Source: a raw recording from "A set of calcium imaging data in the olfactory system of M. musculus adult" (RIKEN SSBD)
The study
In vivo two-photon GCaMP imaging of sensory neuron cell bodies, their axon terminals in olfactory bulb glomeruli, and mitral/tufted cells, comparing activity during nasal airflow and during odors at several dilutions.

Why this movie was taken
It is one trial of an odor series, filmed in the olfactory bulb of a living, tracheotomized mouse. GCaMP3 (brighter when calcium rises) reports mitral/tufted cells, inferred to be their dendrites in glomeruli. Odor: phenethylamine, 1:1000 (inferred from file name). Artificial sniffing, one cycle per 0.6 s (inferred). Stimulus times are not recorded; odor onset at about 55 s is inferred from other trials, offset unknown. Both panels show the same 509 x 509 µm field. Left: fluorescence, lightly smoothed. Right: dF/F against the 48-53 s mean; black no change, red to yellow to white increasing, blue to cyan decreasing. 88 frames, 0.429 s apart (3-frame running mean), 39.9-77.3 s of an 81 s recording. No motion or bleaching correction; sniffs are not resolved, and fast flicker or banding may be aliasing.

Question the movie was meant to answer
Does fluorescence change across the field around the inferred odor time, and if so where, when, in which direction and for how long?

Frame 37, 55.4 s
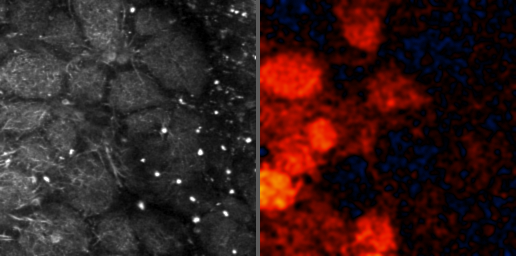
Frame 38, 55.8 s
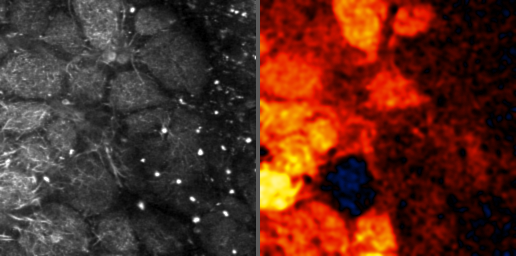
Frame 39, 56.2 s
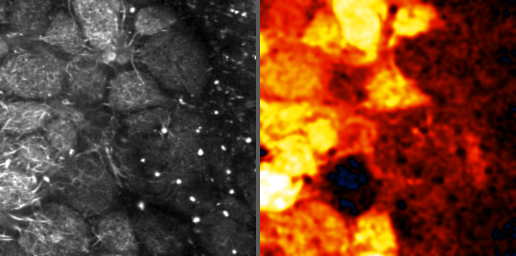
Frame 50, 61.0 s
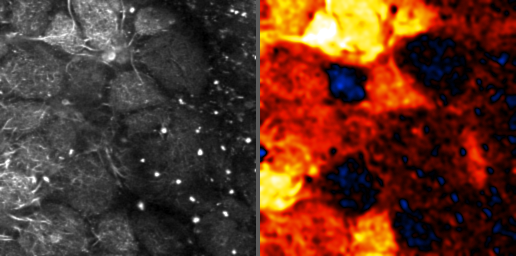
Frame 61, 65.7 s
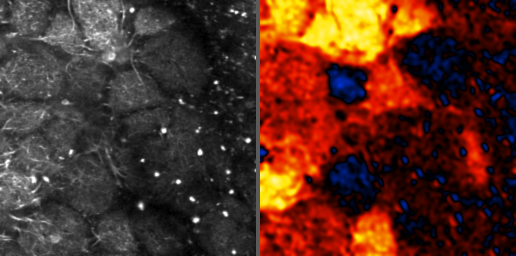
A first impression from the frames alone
One glomerular tuft gives both an early ON response and a larger, longer-lasting OFF-like rebound. Frames and notes: this tuft rises with the first responders and loses most of its rise while neighbouring channels stay high. It is near reference at 68.3 s, then climbs again from 68.7 s to roughly 60-70% with a sharp lower border and brighter filaments in the raw fluorescence. The second rise starts as other tufts collapse and lasts about 8 s. Established: some mitral/tufted cells are reported to respond to falling concentration. Inference: a fairly concentrated odor may push the receptor neurons into saturation or depolarization block, so that they fire again as concentration falls through their working range; release from glomerular inhibition is the alternative. The saturation idea predicts that the rebound shrinks at lower odor dilutions while the response during odor becomes sustained.

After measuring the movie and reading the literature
One smell channel fires again after odor ends
In a mouse's smell centre, one patch of output-neuron branches lights up briefly when an odor starts, falls back to the level of its surroundings, and lights up again for about eight seconds or more when neighbouring patches shut off, in three of three trials of one odor in one field; the cause was not tested.

None of the tests that would establish a cause could be run: no blank valve switch, dilution series, axon-terminal movie or odor profile was offered, and odor offset is inferred from the collapse of neighbouring tufts.

What is seen is secure. In 3 of 3 trials, the left-edge tuft brightens to about twice baseline at odor onset, falls within about two seconds, sits near +0.3, returns close to reference at 68.3 s, then brightens again to about +0.95 and is still near +0.5 when the movie ends. A fixed box, and masks drawn from other trials, give the same curve. The field moves by under half a pixel, fine detail changes by 2-6%, and tuft pixels are essentially unsaturated. Running-mean averaging and the excerpt can blur or truncate the rebound but not create it. The fine structure that brightens late matches the structure that brightened early (r = 0.79; 0.60-0.67 after removing baseline brightness), so the same tuft carries both phases.

Three measurements narrow the original claim. The rebound is not larger than the early peak in dF/F in any trial; local subtraction makes it larger in 8 of 9 combinations, by an amount that depends on the surround. It is not unique: 2 of 12 hand-placed tissue regions rebound, the other being the tuft above. And the plateau is no stronger than its surroundings (-2.2 to +4.9 gray units). The tuft's baseline also drifted before odor by up to +0.20.

The second rise reaches half height 1.2-1.7 s after strongly driven tufts reach half-fall. My preferred cause, inferred at about 55%, is release from inhibition, perhaps with residual odor. The nearest paper I opened, PMC8474650, reports 28 of 500 mitral/tufted glomerular measurements with both ON and OFF responses, a pattern not seen in its sensory input. Against my account, PMC8059884 found little evidence for mitral/tufted suppression by lateral or feedforward inhibition, and this tuft does not fall below reference before rebounding. Receptor-neuron saturation remains possible, though the silencing evidence I found is mainly from neurons lacking OMP. Persistent post-odor activity is a further option.

What is left as new is an example: phenethylamine, two adjacent tufts, a second phase of 8 s or more, three repeats in one field. No claim is made for other glomeruli, odors or animals. The source paper and its Fig. S4 could not be read. The finding is real, mechanistically open and of modest interest.

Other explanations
1) Receptor-neuron saturation or depolarization block, recovering as concentration falls (the first reader's idea), about 25%. For: ON transient of about 2 s, then low; long second phase; washout may take seconds. Against: the complex ON/OFF responses in PMC8474650 were not seen in sensory input; PMC7198493 shows silencing mainly in receptor neurons lacking OMP. Untested here.

2) Persistent post-odor network activity or cortical feedback ('afterimage'), about 12%. For: OFF activity lasting seconds in mouse mitral/tufted glomeruli (PMC13066794). Against: that paper stresses nearly exclusive ON and OFF sets; this tuft does both. Untested.

3) Airflow, mechanical or valve response at the switch, about 6%. For: the dataset studies airflow and no blank is available. Against: local and slow, lasting 8 s or more. Untested.

4) Artefact, spontaneous event or spill from a neighbour, about 2%. For: slight baseline drift before odor and a 2-6% loss of fine detail around the dip and rebound. Against: time-locked in 3 of 3 trials; sharp edges; the tissue just below stays within +0.14; ON and OFF structure match.

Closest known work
NEAREST: PMC8474650 (opened, passages read): two-photon mouse mitral/tufted output; 28 of 500 glomerular measurements had both an ON and an OFF response, 2 had OFF only; complex dynamics 'not seen in the input measurements'. Same: ON plus OFF in glomerular output. Different: I saw methyl valerate and ethyl tiglate named, not phenethylamine; its figures were not viewed, so duration was not compared. Left as new: only this example (phenethylamine, second phase of 8 s or more, two adjacent tufts, 3 of 3 trials).

PMC13066794 (opened, passages read): persistent OFF responses anticorrelated with ON in mouse mitral/tufted glomeruli; suggests release from odor-evoked inhibition. Different: emphasizes separate ON and OFF sets.

PMC11908152 (opened, passages read): nearly half of mitral/tufted glomeruli rise then fall with concentration, linked to inhibition and sensitivity. Different: responses during odor, not at offset; authors say the decrease is not rapid adaptation.

PMC6397952 (opened, passages read): some mitral/tufted cells respond to concentration decrements. Different: spikes, single-sniff scale.

PMC3578271 (opened, passages read): OFF responses in juxtaglomerular neurons follow offset when duration is varied; post-inhibitory rebound in 4 of 7. Different cells.

PMC7198493 (opened, passages read): depolarization-induced silencing of receptor neurons, mainly without OMP. Different preparation; no rebound test read.

PMC8059884 (opened, passages read): glutamate input to mitral/tufted dendrites is temporally diverse, including adapting patterns, and provides little evidence for suppression by lateral or feedforward inhibition; this speaks against my preferred account.

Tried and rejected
Rejected as causes: motion (at most 0.45 px), focus (2-6% detail change against an approximately 95% rise), display saturation (at most 0.1% of tuft pixels), copied files (pre-odor noise uncorrelated), mask chosen on the effect (fixed box and cross-trial masks agree), spontaneous event (3 of 3 time-locked), spill alone (ON is 15-38 gray units above any surround tried; this does not rescue the plateau). Processing: the 3-frame running mean (about 1.3 s) can blur the dip and shift edges by under a second but cannot create a rise lasting 8 s; spatial blur cannot confine it to one outlined tuft; a single optical plane, no projection; unsubtracted detector offset and the baseline choice scale dF/F but the rise is in raw gray values. The excerpt ends at 77.3 s, truncating the rebound. Sniff aliasing cannot be excluded for small ripples, but not a local slow rise. Rejected wording: 'larger' in dF/F and 'one tuft'. Not possible: source paper, dilution, blank, axon terminals.

